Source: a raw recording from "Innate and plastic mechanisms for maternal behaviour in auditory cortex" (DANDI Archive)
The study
Isolated mouse pups emit ultrasonic distress calls, and virgin females co-housed with a mother and litter can learn to retrieve them. The authors imaged calcium in excitatory or inhibitory neurons of the auditory cortex of female mice during pure tones, recorded pup calls and calls morphed to be faster or slower, asking how much sensitivity to calls is innate and how experience and oxytocin shape it.

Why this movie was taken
It is one of many recordings made to compare responses across sounds and animals; it was not chosen for what it shows and may be uneventful. Mouse EV06 (C57BL/6) is a pup-experienced, co-housed virgin; left auditory cortex, in vivo. Two-photon imaging of a calcium indicator (type not recorded) in excitatory neurons; a cell brightens as calcium rises with firing. Pup calls with changed inter-syllable intervals were played, but sound times are not stored. One grey panel, 3.9 frames per s, 59.14 s, cut from raw frames 776-1009 of 1220. Running mean of 3 frames (0.8 s), slight smoothing, fixed contrast, gamma 0.7. No motion or bleaching correction, so shifts of tissue or focus can change brightness. Scale not recorded.

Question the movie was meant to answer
Do excitatory neurons in this field change their calcium signal while tempo-morphed pup calls are played, and which ones?

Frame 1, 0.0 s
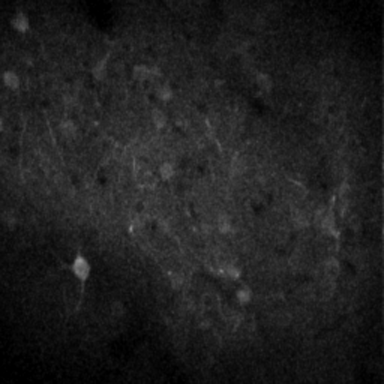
This is a sheet of auditory cortex in a pup-experienced female, where excitatory neurons turn sound-driven input into spikes. Spikes open voltage-gated calcium channels, and the calcium that enters binds the indicator. With common indicators, the signal rises within a fraction of a second and fades over about a second or more, so it reports recent firing rather than single spikes. The experiment asks which neurons respond when the gaps between pup-call syllables are altered, since in earlier work co-housing with a litter changed cortical responses to calls.

At this moment most of the labelled neurons look quiet or only weakly active: their cell bodies barely stand out from the diffuse neuropil, the mesh of dendrites and axons between them. Thin bright segments are probably dendrites crossing the plane, and the small dark gaps are probably unlabelled cells or vessels. One neuron, isolated in a dim region, is much brighter, with processes leaving its soma. It may be firing, but a single frame cannot separate that from abundant indicator or chronically high calcium. The dim regions around it and at the field margins may reflect overlying vessels or sparse labelling, so they do not show silent cortex. This frame serves as a reference, not a proven pre-sound baseline.

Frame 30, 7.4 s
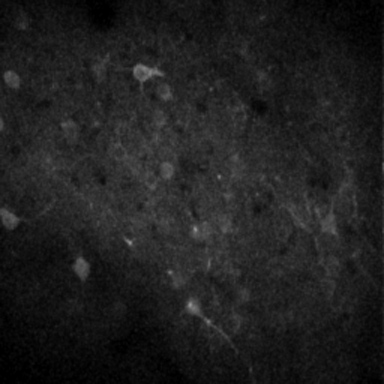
Different small sets of excitatory neurons fire in turn here, while most of the population stays near its starting level. A neuron at the upper-left corner loads first: its soma and a forked process brighten to about 1.0 s, then it loses calcium over some 5 s. A compact source in the middle of the field follows. It begins rising by about 1.3 s, is brightest around 2.6-3.6 s, then fades over several seconds as calcium is pumped out and the indicator releases it. Its signal is concentrated in a compact spot beside a dimmer soma, possibly a thick dendrite passing through the plane.

Between 6.1 and 7.4 s at least three separate neurons switch on: one in the upper field, one at the left edge and one in the lower field, whose calcium also fills a long process, as expected if spikes invade the dendrites. Neighbouring cells and dark gaps keep their positions, so a focus shift is an unlikely cause.

The isolated neuron dims and its processes fade, so its initial brightness was probably partly recent firing. The near-synchronous late group could share a call-evoked input, but spontaneous activity would look the same without sound times.

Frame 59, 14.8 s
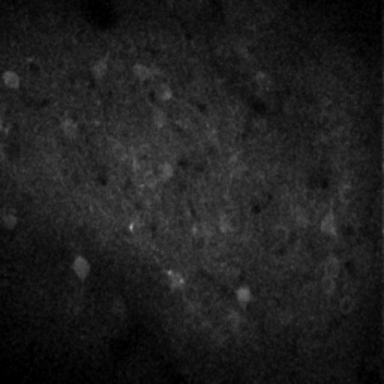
The active set turns over again: the neurons that fired around 7.4 s fall quiet and a different one takes over. The upper neuron loses most of its signal by 8.7 s, while the left-edge and lower neurons peak a little later, fall to about half by 10 s and keep some calcium until about 13-14 s. Such differences may reflect how long each cell fired as well as how fast it clears calcium.

Between 10.0 and 11.3 s a previously faint lower right neuron fires strongly, lighting its soma and the dendrites leaving it. Branches farther up the field appear at the same time and may belong to it or to another cell. Most of these branches dim by 12.3 s while the soma is still fading at 14.8 s, as expected because thin dendrites have more membrane per volume and clear calcium faster.

A nearby cell shows compact bright spots from 10.0 s, probably dendrites crossing the plane. The isolated neuron is steady to about 10.5 s, then loses about half its remaining signal by 14.3 s while faint neighbours keep theirs, so even this level was partly calcium from recent firing. One-by-one activation fits either sparse call responses or spontaneous firing.

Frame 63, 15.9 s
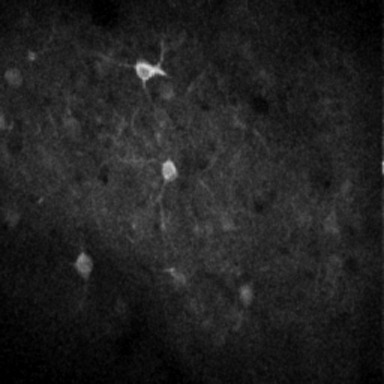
Two neurons fire almost together, and their calcium spreads through much of their visible arbors. The upper cell and a central cell are barely above the neuropil until 15.1 s, begin to stand out at 15.4 s, and climb steeply to 15.9 s with no fading yet. Both show a bright rim around a dimmer centre, as expected if the indicator fills the cytoplasm but is largely excluded from the nucleus. Dendrites emerge as the somata brighten, probably because spikes propagate back into them and open calcium channels there. The isolated neuron more than doubles in brightness from about 14.8 to 15.6 s, starting before the pair, so it probably fires too.

The tissue also moves from about 15.1 s: cells shift together, ring-shaped cells on the right fade from view, and fine neurites appear elsewhere. A change of depth therefore probably contributes, especially to the dendrites, but most neighbouring somata stay dim, so it hardly explains such strong rises. Shared sound input could have recruited these cells; so could movement or arousal, which affects auditory cortex in other work, although most such studies report reduced spiking during movement [PMC6751373].

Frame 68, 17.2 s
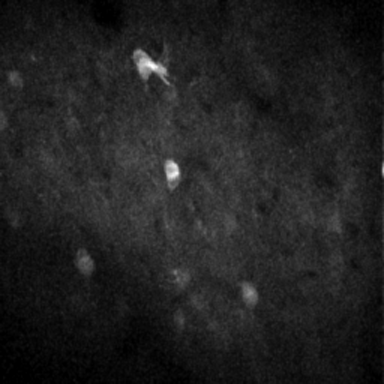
The upper and central neurons stay loaded with calcium while the cortex moves more strongly, so their firing can no longer be read cleanly from brightness. The upper soma is brightest around 16.1-16.4 s and the central one remains bright to 17.2 s, consistent with continued spiking or slow clearance after the earlier burst.

From 16.4-16.6 s these somata look stretched or doubled, and the isolated neuron does too. The three-frame average probably overlays each cell at displaced positions, so their bright bands need not be calcium hot spots, nor is the second outline above the upper cell good evidence of a newly active neighbour.

Their fine dendrites and the surrounding neurites fade together, better explained by motion blur and a change of depth than by synchronous calcium clearance. The lower right neuron brightens modestly, which could be firing or better focus. The animal probably moved, and arousal or movement-related input could have contributed to the pair's firing, but neither is shown here.

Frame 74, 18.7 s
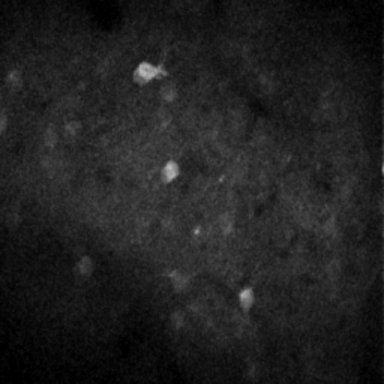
The two active neurons are probably clearing calcium, with no clear sign of another burst. Both somata are still bright at 17.7 s. The central one then loses about 40% of its signal by 18.7 s, while the upper one holds until 18.4 s before dimming; both remain well above the neuropil, which fits a decay lasting seconds. The central soma regains one compact outline by 17.4 s and the second outline above the upper cell is gone, supporting the earlier reading that these were motion artefacts rather than calcium hot spots or a new cell. Their dim nuclear centres are gone too: nuclear calcium may have caught up, or the plane may cut the cells elsewhere.

The imaging plane has probably not settled at one depth. A faint round neuron beside the upper cell becomes clearer, faint cells at the margins dim, a dark line resembling a capillary appears and fades, and small bright points, probably dendrites in cross-section, emerge below the central cell. The upper cell's downward process disappears by 18.2 s. Focus therefore may account for part of the pair's decline. The isolated neuron's smooth dimming since 15.9 s looks more like clearance. The lower right neuron brightens further to 18.2 s and stays bright, so its earlier rise was not just a brief blur, though firing remains unproven.

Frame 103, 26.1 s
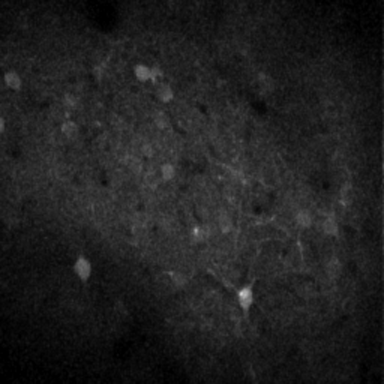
The excitatory neurons return to staggered firing as the paired burst clears. The central soma sinks nearly to neuropil level by 24.8 s, while the upper one dims more slowly. By 20.0 s the compact spot beside a dim soma, probably the thick dendrite active early on, brightens along with a short process of a lower neuron. Some of this may be refocusing, but both then fade while neighbouring cells remain visible, which favours a calcium transient.

The isolated neuron, still dim at 21.2 s, is bright by 22.5 s with calcium in its process, then decays gradually over about 5 s. Its outline keeps the same shape and faint neighbours hold steady, so this is probably firing. Scattered neurites also light up at 22.5 s, probably from cells firing outside the plane.

The lower right neuron fades through 24.8 s, then fires again by 26.1 s, filling its soma and radiating dendrites. More distant branches brighten too, though their ownership is unclear; they lit up with this cell at 11 s as well. Call-evoked and spontaneous firing remain inseparable.

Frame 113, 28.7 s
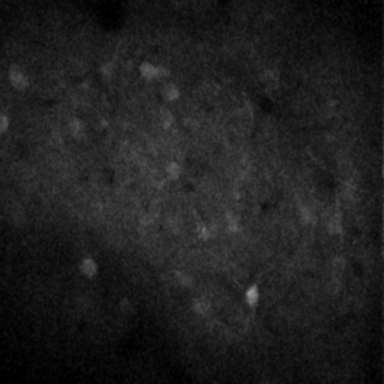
The lower right neuron clears calcium after its burst, and no other excitatory neuron fires strongly. Its dendrites and the more distant branches lose most of their signal by 26.6-26.9 s, while the soma stays bright and declines slowly to 28.2 s. Neighbouring cells and the round dark gap barely change during that first drop, so this supports the earlier view that thin dendrites clear calcium faster than the soma. One short neurite near the gap outlasts the other branches to 26.9 s, so it may belong to another cell. The lower neuron that fired at 7.4 s and its oblique process become faintly visible from about 27.1 s, a weak change that could be slight firing or focus.

From 27.4 s the gap changes shape, and between 27.9 and 28.7 s the tissue slides sideways, so a depth change probably contributes to later fading. The lower right soma dips at 28.4 s and is brightening again at 28.7 s as fine processes reappear above it: either refocusing or the onset of another burst. The same movement probably explains the compact spot splitting and blurring. The upper and central neurons do not brighten with this large shift, so movement of the tissue alone does not make them light up. The isolated neuron keeps the slow decline that began at 22.5 s, as expected of clearance.

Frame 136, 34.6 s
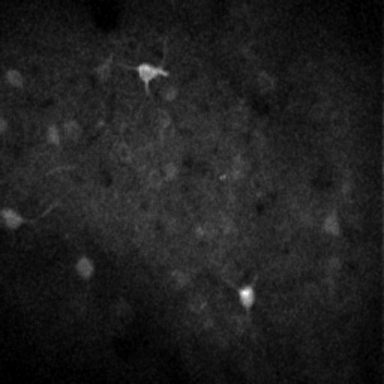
The staggered firing resumes and ends in a near-synchronous group. The lower right neuron loads with calcium again by 29.7 s, in a burst that probably began around 28.7 s as its processes reappeared. It fades through 33.3 s, then fires again by 34.6 s.

A neuron in the upper left, previously lost in the neuropil, fills its soma and several dendrites from 30.7 s. It is brightest around 31-32 s, then clears; by 34.6 s only a dim soma remains, while its round neighbour barely changes, favouring firing over refocusing. The isolated neuron rises at the same time, nearly tripling between 30.2 and 31.2 s before a slow decline, so it probably fires with the upper-left cell.

Between 33.5 and 34.6 s the upper neuron and one at the left edge switch on with their processes, as the lower right cell climbs again. Most nearby somata stay dim. The upper cell is probably the one active at 15.9 s, but no central soma joins it, so that pairing is not fixed. Common call-evoked input could recruit this group, but so could spontaneous coincidence.

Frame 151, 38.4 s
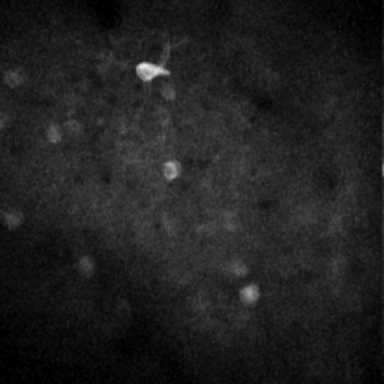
The upper and central neurons fire together again, the same pairing seen at 15.9 s. The previous group clears first: the left-edge cell loses its process by about 35.8 s, and the upper and lower right somata fade gradually. The upper cell is still dim at 37.9 s, when the central one is just emerging as a ring; by 38.4 s both have risen steeply, and an ascending dendrite of the upper cell has filled with calcium.

Depth shifts here too: the left-edge soma blurs and a triangular cell on the right disappears as the tissue slides near 38.4 s. The round neighbour of the upper cell barely changes, so refocusing alone hardly explains the pair's rise. Recurrence makes shared drive more plausible, though the upper cell also fired without its partner at 34.6 s. Both joint events accompany tissue movement, so arousal or movement-related input competes with calls as the cause; the larger slide near 28 s, however, recruited neither cell.

Around 35.3-36.6 s, a cell next to the lower right neuron emerges with bright spots and a long neurite, and keeps its signal to 38.4 s while the lower right soma fades. It is probably firing, though the plane change makes this less certain. The isolated neuron dims smoothly, as in its earlier clearances.

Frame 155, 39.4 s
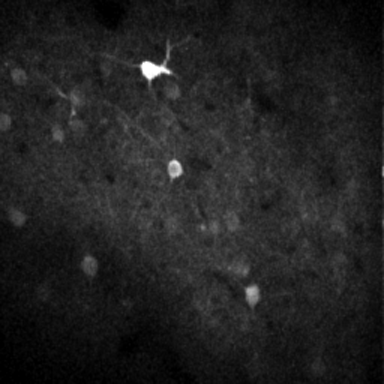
The upper and central neurons keep accumulating calcium, so their shared burst probably outlasts its onset at 38.4 s. The upper soma gains most, rising until its dimmer centre is lost by 39.2 s; the display is clipped there, so its true peak cannot be read. Its sideways dendrite and the stub below the soma stand out by 38.9 s, consistent with spikes invading several branches. The central soma rises less and keeps a bright cytoplasmic rim around its nucleus. An oblique neurite leading to it, probably its dendrite, appears by 38.9 s and weakens by 39.4 s while the soma stays bright.

The cortex is also shifting and returning to a sharper plane: the lower right cell shows a tapering base, and dark capillary-like lines emerge. Refocusing therefore contributes to the neurites, including bright segments beside a faint upper-left soma, whose firing remains uncertain. It explains the upper soma's rise less well, since its round neighbour stays dim. The isolated neuron also begins to brighten, probably a mixture of sharper focus and new firing.

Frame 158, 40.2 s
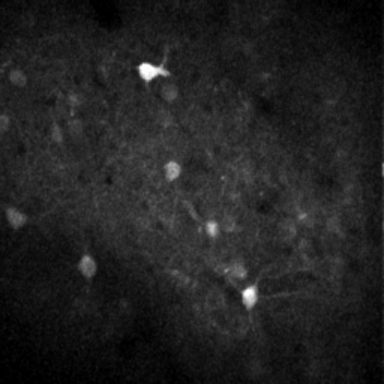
The active set is handing over: two lower neurons take up calcium as the upper and central pair appears to pass its peak. The soma beside the compact spot, faint at 39.4 s, stands out by 39.7 s along with an oblique process, probably its dendrite, and brightens until about 40 s. The spot does not rise with it, so the two probably belong to different cells. The lower right neuron climbs throughout, and neurites beside and above it appear from 39.7 s, consistent with spikes invading its dendrites; the cell next to it brightens as well. The isolated neuron gains more than half again in the same 0.8 s, so it probably joins this group.

The central soma dims and its nuclear outline blurs, while the upper soma stays near the display limit but loses its sideways dendrite. Faster clearance from thin branches could explain that, but depth is changing too: a round cell beside the newly active soma fades and other neurites come and go. Such refocusing could exaggerate the handover, though it hardly explains strong somatic rises. Staggered call-evoked and spontaneous firing both remain possible.

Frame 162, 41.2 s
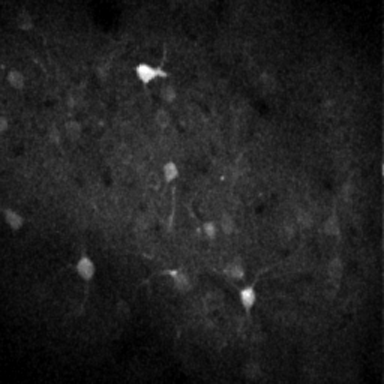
The two lower neurons that joined at 39.7 s are already clearing calcium, the one beside the compact spot fastest. Its soma dims steadily from 40.2 to 41.2 s, losing nearly half its signal, while a round neighbour that had faded becomes clearer, so loss of focus alone is a weak explanation and its firing was probably brief. The lower right neuron loses its sideways dendrite by 41.0 s but keeps a bright soma, again consistent with faster clearance from thin branches. The upper neuron declines slowly: less of its soma reaches the display limit than at 39.4 s, though its ascending dendrite remains visible, so it has probably passed its peak.

A descending process, probably the central neuron's dendrite, appears by 40.5 s and sharpens while that soma slowly dims. A faint ring-shaped cell below the upper pair also emerges, so this is better explained by a depth change than by renewed firing. The isolated neuron reaches a plateau with its lower process filled, as expected after its recent rise. In the lower field, a short segment and its curved neurite brighten progressively beside a dim soma: either local calcium entry or a dendrite entering the plane.

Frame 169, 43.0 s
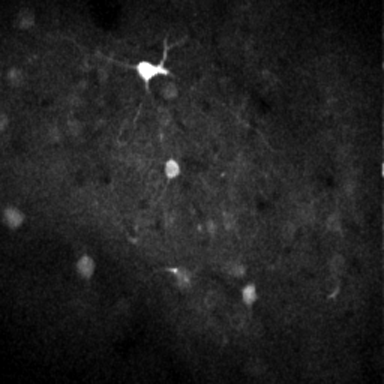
The upper and central neurons fire again before their earlier calcium load has cleared. Both somata hold or fade slightly to 42.0 s, then rise together from 42.5 to 43.0 s; the central one regains a bright cytoplasmic rim, while the upper one saturates the display. The upper neuron's ascending dendrite brightens and shows its fork, a long lateral dendrite extends from the soma, and thin descending branches appear by 42.8-43.0 s, as expected if renewed spikes invade much of the arbor. Just before, around 41.5-42.2 s, the corner neuron active at the start fires briefly, again filling its forked process, and the left-edge neuron begins to load with calcium.

The plane shifts too: faint round cells blur. The central neuron's straight descending process vanishes as its soma brightens, replaced by a thin oblique one, so focus influences which dendrites are seen. The upper cell's round neighbour stays dim, favouring real firing. The lower right neuron dims and loses its dendrites, probably through both clearance and defocus. A third joint rise strengthens the case for shared drive, but it comes with tissue movement like the other two, so calls, movement-related input and spontaneous activity all remain possible.

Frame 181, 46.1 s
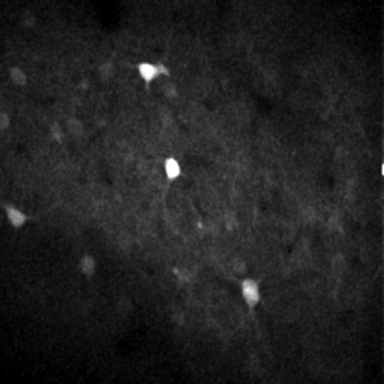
The central neuron now fires more strongly than its partner, so the pair shares an onset but not a time course. Its soma climbs from 43.0 s, hides its dim nucleus and reaches the display limit by about 44.5 s. Lateral and descending dendrites strengthen with it, and by 45.1 s branches on both sides carry calcium, consistent with a spike burst invading much of the arbor. They fade by 46.1 s while the soma stays saturated. Faint upper-left cells that emerged at 44.5 s remain visible, so clearance probably contributes to that fading.

The upper neuron is probably clearing calcium: its lateral and descending branches weaken by 44.0 s, then its ascending dendrite, though its saturated soma hides much of any decline. Sudden dimming of the dendritic base beside it at 46.1 s may also involve focus.

The lower right neuron brightens between 45.6 and 46.1 s as processes appear, suggesting another burst. The left-edge cell climbs steadily to its brightest level so far and gains a tapering outline, so it is probably firing too, while the isolated neuron halves in a smooth decline that fits clearance. Faint cells elsewhere change little, so depth is a weak explanation for either. Staggered recruitment still cannot be tied to call timing.

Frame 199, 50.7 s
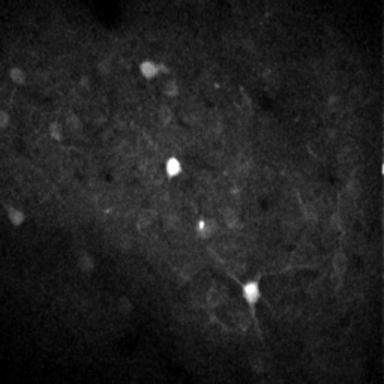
The upper neuron is clearing calcium while its central partner remains heavily loaded, so the pair's time courses diverge further. The upper soma falls steadily from the display limit to less than half its level by 50.7 s, while its round neighbour barely changes, which favours real clearance. The central cell loses its descending dendrite by 46.9 s yet stays saturated; clipping hides whether it keeps firing or is slowly clearing a large load. The left-edge and isolated neurons also fade smoothly throughout, as expected of clearance.

The lower right neuron probably fires repeatedly: it peaks near 46.6 and 48.1 s, sags by about 49.1 s, then climbs again by 50.7 s, when several dendrites fill. The compact spot follows its own course, brightening around 47.1 s, sinking until 49.6 s, and brightening more sharply by 50.7 s. This last rise coincides with the lower right burst and could reflect shared input, but the spot's early transients in this recording came without that cell. The tissue also shifts around 49.9 s, briefly doubling the central soma's outline, and neurites then appear across the field, so refocusing probably contributes to them. Without sound times, a call response remains unproven.

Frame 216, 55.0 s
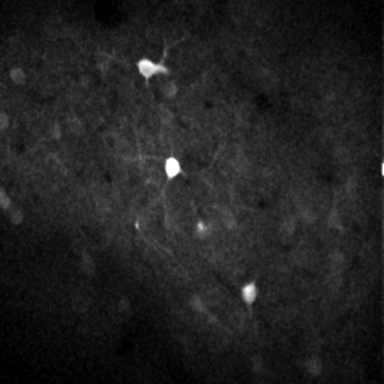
The central neuron clears its large calcium load and then fires again, leading its upper partner this time. Its soma falls below the display limit after 50.7 s and dims to 53.5 s, but is saturated by 54.3 s as its descending dendrite appears. By 55.0 s lateral and further thin branches carry calcium too, consistent with spikes invading much of the arbor.

The upper neuron fires without its partner by 51.5 s, brightening with its ascending dendrite while the central soma fades. It stays bright to 52.2 s, dims through 54.3 s, then rises sharply with several dendrites by 55.0 s. Its round neighbour changes little, favouring firing over refocusing. The pair therefore does not always share an onset: common drive may overlap with separate inputs, or one cell may be slower to respond.

The lower right neuron is near its brightest at 51-52 s, overlapping the upper cell's burst. It loses its dendrites well before its soma fades to 54.3 s, again fitting faster clearance from thin branches, and its soma then rises again by 55.0 s. The lower neuron that fired at 7.4 s reappears with its oblique process at 54.7-55.0 s, probably a small transient. The compact spot splits and re-forms as depth shifts, so its dimming is ambiguous.

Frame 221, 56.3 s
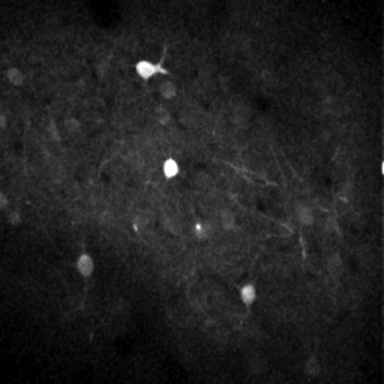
The upper and central neurons stay heavily loaded with calcium after their burst, while the isolated neuron switches on. It climbs steeply from near invisibility, showing a dim nucleus by 55.6 s and then thin processes, with the same outline as in its earlier rises. It gains several-fold while faint cells nearby change only modestly, so it is probably firing, as at 22.5 s. Long neurites strengthen across the right side as they did around 11 and 26 s, probably the arbor of a cell firing outside the plane.

The upper cell's lateral dendrite stays visible to 55.6 s and then fades, as do the central cell's lateral and descending branches, though both somata remain near or at the display limit. Faster clearance from thin branches fits, but so does loss of focus, and clipping hides whether the central cell is still firing. The plane probably slides somewhat as well: faint round cells below the upper neuron and to its left sharpen, so refocusing may add to the neurites.

The compact spot tightens, again consistent with a dendrite crossing the plane. The lower neuron with the oblique process fades back toward the neuropil, and the lower right soma dims modestly, an ambiguous change.

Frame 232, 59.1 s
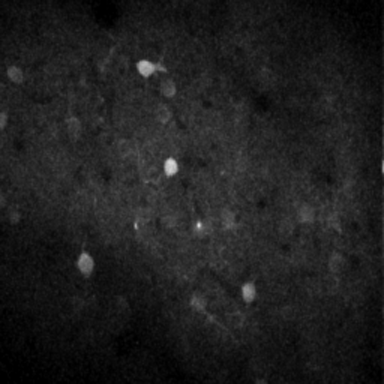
The upper and central neurons are finally clearing calcium, with no new burst as the recording ends. Both somata drop below the display limit and dim through 59.1 s, and the upper cell's ascending dendrite nearly disappears. Their round neighbours change little, favouring declining firing over defocus, and the slow fall fits a large load leaving somata after thin branches have cleared.

The long oblique neurites on the right fade by about 57.6 s and a vertical one beside them by 58.1 s, while others beside and below the compact spot appear briefly around 57 s. Meanwhile the isolated neuron stays bright, so brief firing by out-of-plane cells is the likelier cause, though a small depth change could swap thin processes without losing a soma. The lower neuron with the oblique process emerges again from 58.1 s, as does a dark capillary-like line, so its firing is uncertain.

Over the minute, a few excitatory neurons fired repeatedly, but without sound times none can be called call-responsive.

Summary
Excitatory neurons in auditory cortex turn synaptic input into spikes. Spikes open calcium channels, and the indicator reports that entry as a quick rise and a decay lasting seconds. In this field, activity was sparse and changed hands: most cells stayed near the neuropil level while a few fired in turn. A corner neuron was active at 1 s and again at 42 s; upper, left-edge and lower neurons switched on around 6-7 s, and the lower right cell at 10-11 s. An upper and a central neuron then rose together at 15.4-15.9, 38.4 and 42.5-43.0 s, and in close succession at 54.3-55.0 s. The upper cell also fired without its partner near 7, 34 and 51.5 s. The lower right neuron was active repeatedly, clearly at 26.1, 29.7, 34.6, 40.2 and 50.7 s. The isolated neuron brightened steeply near 15, 22, 31, 40 and 56 s and decayed slowly each time. Dendrites often brightened with their somata and faded first, as expected if spikes invade them and thin branches clear calcium faster. The pair was much brighter at 59.1 s than at the start, though declining. Depth shifts make many fainter changes uncertain.

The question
The movie answers this partly. Some excitatory neurons do change their calcium during the recording: most securely the upper and central cells (quiet at 0.0 s, bright at 18.7, 38.4 and 46.1 s), the lower right cell, the left-edge cell and the isolated neuron. The upper cell's round neighbour stayed dim through the pair's rises, so refocusing alone hardly explains them. The isolated neuron changed about tenfold with an unchanged outline while faint reference cells varied far less, so it too was probably firing. Many thin neurites are poor candidates because they come and go with depth. Whether any change was a response to calls, or depended on tempo, is not answered: sound times are missing, and movement, arousal or spontaneous firing could produce the same transients. The same cells also rose and fell in another recording of this field with prototypical and non-prototypical calls, so their activity is not peculiar to tempo-morphed ones. Apparently quiet cells may also respond below detection.

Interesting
1. The upper and central neurons repeatedly became active close together, but with different durations and changing order. They may share input while each also receives its own; in the other recording of this field they also rose both together and apart. Confidence is moderate for the pairing, low for its cause: three of the four joint events came with tissue movement, yet a large shift near 28 s recruited neither cell. Motion-corrected traces aligned to sounds and body movement, tested against shuffled timing, would help; paired recordings could seek a connection.

2. The pair's calcium built up late, with repeated bursts on an incomplete decay. This could mean growing drive, a state change or slow clearance. Confidence is moderate, limited by clipping and depth. Unclipped traces from the whole recording and a second, depth-stable reference label could separate these.

3. Both somata showed a dim nucleus at burst onset, near 15.9 and 38-39 s, yet looked evenly filled a few seconds later, as by 18.7 s and again at 59.1 s, below the display limit. Nuclear calcium may lag and then rise with firing; in hippocampal neurons nuclear calcium strongly controls gene expression [PMC2718706]. Confidence is low: a different plane would look alike, and the indicator's access to the nucleus is unknown. Fast volumetric imaging with a nuclear-targeted indicator could test it.

